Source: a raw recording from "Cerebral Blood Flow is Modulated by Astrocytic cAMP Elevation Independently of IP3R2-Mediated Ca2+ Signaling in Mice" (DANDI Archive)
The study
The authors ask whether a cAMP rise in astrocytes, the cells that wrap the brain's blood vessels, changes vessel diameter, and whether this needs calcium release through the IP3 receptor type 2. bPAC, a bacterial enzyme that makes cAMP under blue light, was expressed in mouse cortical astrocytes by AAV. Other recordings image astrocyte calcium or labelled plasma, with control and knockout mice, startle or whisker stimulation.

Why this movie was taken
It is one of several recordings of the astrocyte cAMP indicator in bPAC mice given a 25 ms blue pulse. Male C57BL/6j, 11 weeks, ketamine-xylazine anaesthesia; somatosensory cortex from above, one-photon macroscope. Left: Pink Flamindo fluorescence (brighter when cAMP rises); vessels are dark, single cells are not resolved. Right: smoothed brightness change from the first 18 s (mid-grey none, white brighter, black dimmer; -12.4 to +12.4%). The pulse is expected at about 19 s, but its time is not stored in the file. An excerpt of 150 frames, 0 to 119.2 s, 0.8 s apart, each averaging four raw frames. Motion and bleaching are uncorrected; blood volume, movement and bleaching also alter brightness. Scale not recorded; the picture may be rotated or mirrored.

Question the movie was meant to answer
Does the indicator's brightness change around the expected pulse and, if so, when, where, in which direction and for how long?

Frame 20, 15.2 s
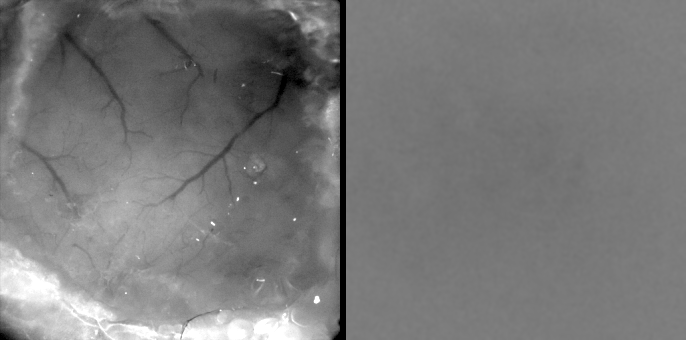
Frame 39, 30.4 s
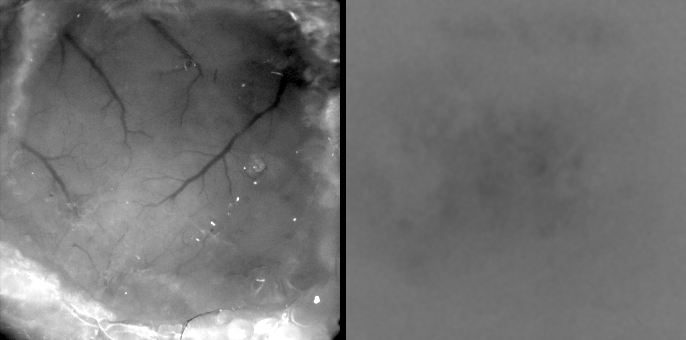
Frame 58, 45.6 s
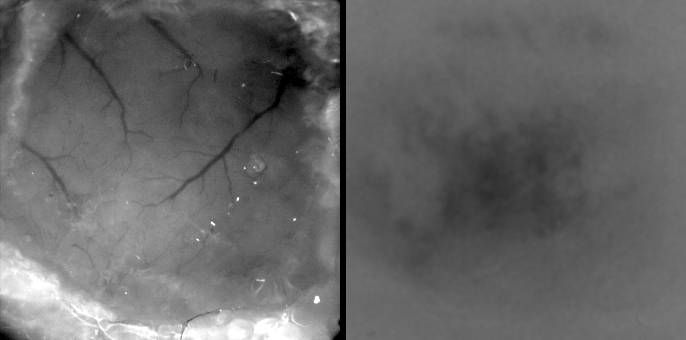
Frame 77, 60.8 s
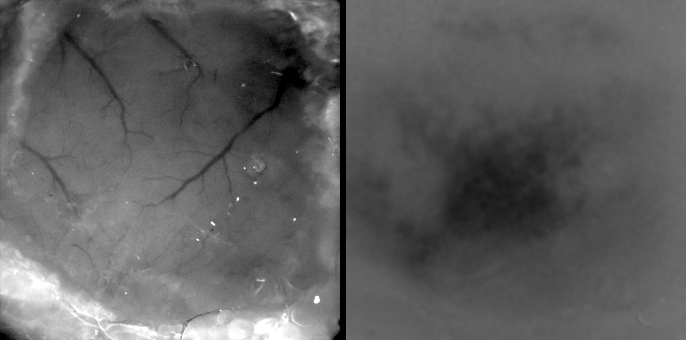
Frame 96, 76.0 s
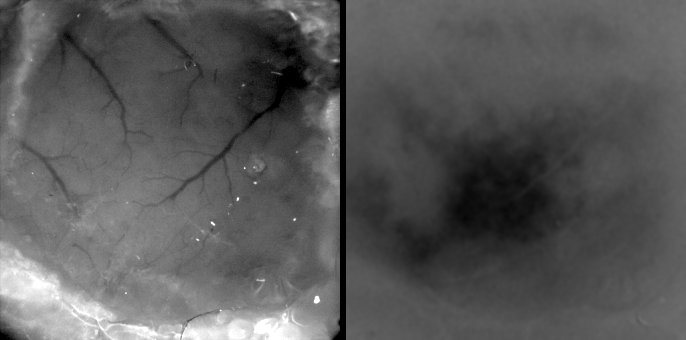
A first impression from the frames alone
Dimming speeds up beyond the vessel tip after the transient, while tissue nearer the vessel slows. The notes measured about 20% faster loss beyond the tip at 35-56 s than before the expected pulse, while tissue nearer the vessel slowed by about half. Bleaching under constant light should only slow. The decay of the brief brightening can steepen the fall until about 40 s, but not easily afterwards. A second, local, delayed process is possible: more blood in small vessels, acidification, a cAMP undershoot through phosphodiesterase activation, or indicator photochemistry. The cause is inference.

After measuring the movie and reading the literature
Fading seems to speed up; mostly overlapping signals
After a light pulse the fading of a cAMP sensor in mouse cortex seems to speed up in one patch, but most of that is the end of the brief brightening; what remains is fading that holds a near-constant rate and then stops, unlike simple bleaching, for an unknown reason.

First, what is missing: no Pink Flamindo recording without pulse or without bPAC was available, haemoglobin was not imaged, and the source paper could not be found. Every statement about cause is inference.

Pink Flamindo, a red sensor that brightens with cAMP, fades strongly in this movie. The first reader saw the fading speed up after the pulse beyond a vessel tip, while tissue nearer the vessel slowed, and proposed a second, delayed local process.

The raw numbers hold. From 0-18 s to 35-56 s the three tip regions change by x1.09-1.15; nearer the vessel the rate falls to x0.48-0.62. Movement does not explain it.

The speeding-up mostly goes when ordinary contributions are removed. Edge pixels also dim slightly faster later. The pulse causes a brief brightening, clear in three other bPAC movies, still at 12-27% of peak at 38-41 s; its fall steepens the decline. With drift and transient removed, tip ratios are 0.94-1.10 with three templates, and 0 of 605 blocks exceed 1.1 with the slowest template. Against this, the lower left stays at 1.08-1.13, and at x1.22 template-free at 46-56 s, so a small local acceleration is not excluded. In rec_16129968, the only other strong-loss movie, 0 of 7 regions speed up.

The contrast between regions is real, and its shape is less ordinary. Bleaching of mixed pools should slow from the start. In the central patch the loss instead stays near constant, then stops: y225,x120 loses 1.3-1.5 %/10 s until 70 s, then 0.35. Sums of exponentials fit at least twice as badly as a free convex curve in 136 of 605 blocks here and 78 of 591 in rec_16129968. That is two movies, chosen because they lose signal strongly; the other three cannot test it.

Brighter tissue breaks later here (r=0.75) but hardly in the second movie (r=0.27), so an emptying store is only a suggestion. The loss began before the pulse and does not recover, which speaks against an undershoot. Vessel width barely changes to 56 s but creeps up 3-4% by 112 s in two segments, so a small blood contribution remains possible. Sensors built on mApple have complex photochemistry (PMC3586699), my leading guess; raised resting cAMP through bPAC dark activity (PMC8522238) and pH (PMC5544736) remain possible.

I found no printed match for the constant-rate-then-stop shape in a limited search. The claimed acceleration scores low, as mainly an overlap of known signals; the shoulder is a modest lead.

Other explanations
1. More blood in small vessels, about 5%: width of the large vessel is 5.45, 5.37, 5.37, 5.47 px at about 0, 16, 36, 56 s and its contrast falls from 8.4 to 7.8%. Against my reading: width/depth measure then creeps up to 5.62 px (3%), and a tip branch from 4.35 to 4.52 (4%), by 112 s. Capillary volume was not measured and no reflectance exists.
2. cAMP undershoot by phosphodiesterase, about 5%: strong loss precedes the pulse and does not recover by 119 s; rec_16129960 has a larger transient (about 2.3%) and no comparable loss.
3. Acidification, about 5%: Pink Flamindo brightens with pH (PMC5544736); not measured.
4. Movement or focus: unlikely. Shift 0.00 px at eight times, relative contrast 0.0190 to 0.0187. The doubled contrast in a check came from the display floor and gamma.
5. Lamp drift: contributes to all regions, cannot give opposite changes in neighbours.
6. A travelling wave: a plane explains 54% of break-time variance in the main movie (about 5 px/s) but 13% in rec_16129968. Not excluded. Loss is already present in all regions when the clip starts.
7. Blue-light photoswitching by the pulse: cannot explain loss before it; lasts about 1 s in related sensors.

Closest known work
Nearest: PMC3586699 (opened). Same: mApple-derived red sensor with photoswitching and multi-state bleaching; a second sensor, RCaMP1h, appeared to bleach more slowly for the first minutes of lamp light. Differs: calcium sensors, not in mouse cortex; no constant rate then stop in the passages read. Left as new: that shape in Pink Flamindo in vivo, patchy, in 2 of 2 strong-loss movies.
PMC5544736 (opened): Pink Flamindo itself, with bPAC in HeLa cells and in mouse astrocytes; pH sensitivity, Kd 7.2 uM, basal cAMP signal; blue light alone had little effect. No such fading in the passages read.
PMC13034455 (opened): biexponential red-protein bleaching at kW/cm2.
PMC11095934 (opened): blue-light artefact in RdLight1.
PMC8522238 (opened): bPAC dark activity can raise resting cAMP; other cells.
PMC6981284 (opened): astrocyte Pink Flamindo in vivo; no such fading in the passages read.
PMC5290324 (opened): light alone dilates vessels.

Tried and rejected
Log rates, replaced by linear dF/F0. Stretching the transient template fitted worse in most regions, better in y225,x120 and lower left. Bootstrap intervals of a check (edge-smoothing bias). Exponential fits of checks (scaling, possible clipping, incomplete convergence), redone in a check. One exponential plus a line fits better than a hinge in about three quarters of pixels, so the stop is local and break times elsewhere are not meaningful. Ratios depend on the reference chosen.
Processing: the clip is raw frames 231-830, so about 46 s of earlier recording is unseen and true onset is unknown. Averaging four frames and smoothing cannot create a 35 s trend. Summing light over depth mixes pools, which would round a stop, not make one. Right-panel clipping was avoided by using the left panel; its gamma was inverted from 8-bit values.

